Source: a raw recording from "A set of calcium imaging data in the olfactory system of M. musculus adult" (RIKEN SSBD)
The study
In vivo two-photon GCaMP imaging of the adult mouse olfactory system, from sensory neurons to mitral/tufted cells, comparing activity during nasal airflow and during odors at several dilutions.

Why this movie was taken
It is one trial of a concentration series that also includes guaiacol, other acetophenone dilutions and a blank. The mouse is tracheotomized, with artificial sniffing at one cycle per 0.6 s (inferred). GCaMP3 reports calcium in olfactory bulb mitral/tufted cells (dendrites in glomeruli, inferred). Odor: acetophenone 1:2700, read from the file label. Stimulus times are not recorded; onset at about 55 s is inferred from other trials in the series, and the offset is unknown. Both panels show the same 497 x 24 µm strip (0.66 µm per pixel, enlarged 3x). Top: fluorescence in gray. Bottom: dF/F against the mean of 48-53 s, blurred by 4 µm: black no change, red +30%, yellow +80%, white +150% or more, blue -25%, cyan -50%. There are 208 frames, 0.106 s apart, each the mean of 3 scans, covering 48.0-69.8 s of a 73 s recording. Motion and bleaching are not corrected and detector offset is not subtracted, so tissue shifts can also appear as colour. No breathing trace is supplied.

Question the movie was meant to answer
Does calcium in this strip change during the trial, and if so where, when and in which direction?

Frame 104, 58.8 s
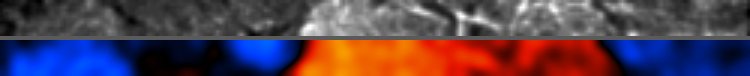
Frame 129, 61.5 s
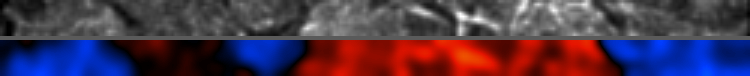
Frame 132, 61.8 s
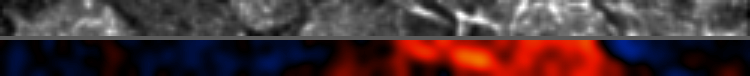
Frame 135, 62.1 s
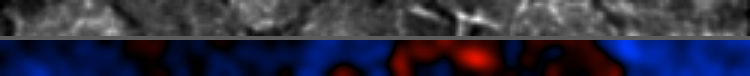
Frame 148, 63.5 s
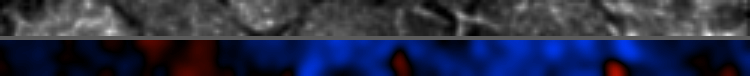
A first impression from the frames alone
Response offset reveals a hidden functional boundary inside the central domain. Frames: at onset (55.2 s) the strand-side part rises within the same apparent domain as the core. At 61.7-61.8 s the core is nearly at baseline, but the strand-side part remains clearly raised, with a steep edge between them, and fades with the tufts beyond the border. The domain therefore fires with the core at onset and lets go with the slower responder at offset. Inference: it could be a second glomerulus, overlapping tufts from two glomeruli at different depths, or a compartment whose dendrites clear calcium slowly. Notes 5-7 raised the two-glomerulus possibility and noted a late edge compartment; the split at offset is the strongest evidence for it here.

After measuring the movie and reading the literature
Neighbour-like fibre mimics a hidden boundary at offset
When the odor response ends, one side of an odor-responsive patch seems to stay active longer, but most of that late glow comes from a bright fibre that follows the timing of the slower neighbouring patch and from one thin slow line, while the dark tissue beside them switches off with the rest of the patch.

The first reader saw that, as this acetophenone response ended, the strand-side part of the central domain stayed bright after the core had gone dark, and took this as a hidden functional boundary. Three tests that would settle the cause cannot be run: a z-stack, a focus control and repeat trials. All movies are one mouse and one strip.

The late signal is real. At 61.93 s the core is within 14% of baseline while x 396-452 is 29-51% above it. Motion, saturation and repeated frames do not account for it.

The late patch is not a compartment. A bright oblique process, a thin upright line and a dark oval make up 32, 26 and 33% of its area. Their shares of the signal are 13, 35 and 47% at onset, 36, 31 and 28% at plateau, and 54, 33 and 5% at offset. The oval switches on with the core at 55.17 s and off with it at 61.50 s.

The process has the neighbour's timing. In 4 of 4 odor movies it follows the neighbour's tufts once the core is removed (partial r 0.85-0.99), while the oval follows the core (0.95-0.99). In acetophenone 1:100 the core lasts until about 65 s and the process drops out at 62.35 s, with the neighbour. A locally slow compartment would not do that. The reader's clustering test finds no offset-only border in the main movie.

Several results limit this. The process carries some core signal (weights 0.3-0.5), and no in-plane connection to the strands is seen. In the main movie held-out tufts predict it no better than the core does (R2 0.75 and 0.74); the strands do better (0.91). Thus shared timing is seen; that it is the neighbour's dendrite is inferred.

The thin line makes the edge look steep. It rises with the core and outlasts it by about 3-4 s (z 8.9), clearly in 1 of 4 odor movies and weakly in one other. Its baseline contrast differs between movies, so a change of plane could explain where it is missing. Sister-cell temporal diversity is documented.

Processing matters. Averaging three scans cannot create a 0.5 s lag, but the 4 µm blur and division by a near-floor baseline make two thin structures look like a solid patch, and the 24 µm strip hides where the process goes.

The reader's option of overlapping tufts from two glomeruli is therefore the nearest to right; a second glomerulus or slow compartment is not supported. Mixed-response glomeruli are published (PMC6265328). The source paper was not found. What remains new is one ordinary example and one small unexplained line.

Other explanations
1. An independent cell, for example a juxtaglomerular cell, whose timing merely resembles the neighbour's (about 8%). For: no in-plane connection to the strands and half-rise differences up to 0.5 s. Against: partial r with the tufts 0.85-0.99 in 4 of 4 odor movies.

2. A second small glomerulus or area-wide functional compartment (about 5%). For: strand-side pixels are raised at 61.7-62.1 s. Against: the oval, 33% of the area, holds 5% of late deltaF and follows the core in 4 of 4 odor movies.

3. Slow calcium clearance across the region (about 2%). Against: the oval half-falls at 61.50 s like the core, and in Acp100 the core outlasts the process (65.20 against 62.35 s), reversing the order.

4. Motion, focus or display as the main cause (about 3%). Against: shift at most 0.15 native px, no saturation, and onset and offset patterns differ in the predicted way. Focus is untested: correlation of x 120-240 with baseline drops during odor (0.86 in the main movie, 0.54 in Acp100), but that area itself responds, so this cannot separate focus from activity.

Additional, not exclusive: a slow thin line at x about 400. It is seen; its cause is untested. It could be a sister neurite of the core, another cell type, or a small axial shift. It rises with the core (55.17 s) and gives the split its sharp edge in this trial.

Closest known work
Nearest opened: PMC6265328 (passages read). Glomeruli with microdomains of distinct odor tuning, 4.8% in OMP+/- mice and 24.7% in OMP-/-, with domain proportions changing between planes 20 µm apart. Same: two response profiles within one apparent outline. Differs: sensory axons, odor tuning rather than offset time, contiguous patches rather than a thin process. Left as new: only this one example in mitral/tufted signal, seen through offset timing.

PMC6597857 (passages read): artificial inhalation and two-photon imaging show differing response durations among mitral/tufted cells and diversity among sister tufted cells of one glomerulus. Same: temporal diversity that could cover the slow line. Differs: cells and inhalation-triggered averages; no border tested in the passages read.

PMC5890244 (passages read): sister M72 mitral/tufted cells have diverse, odor-dependent temporal responses. Differs: spikes, first sniff after onset, not odor offset.

PMC6397951 (abstract only): glomerulus-specific onset latencies narrowly confined within a glomerulus; agrees with core and oval sharing timing.

PMC3578271 (abstract only): juxtaglomerular cells coding onset or offset, clustered around glomeruli; a possible source of the process or slow line.

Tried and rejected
Two-class clustering by onset, plateau and offset, the reader's own test: in the main movie the border sits at x 453-456 in all three windows, with 33%, 17% and 36% of the region assigned to the neighbour, mainly along the diagonal process. No offset-only border appears. It recovers the obvious core/neighbour border, so it can find one. In other trials it is less stable: the border moves to x 393 (Gua900 offset), 414 (Acp100 offset) and 513 (Gua2700 offset), where core or overall signal is weak or slow.

A uniform core+tufts model for the whole region was rejected as incomplete because oval, process and line differ. Half-rise and half-fall times of core, oval and line in the guaiacol trials were not used, since those responses are too small. An in-plane anatomical connection between process and strands was looked for and not found. Pattern correlation as a focus test was rejected as uninformative.

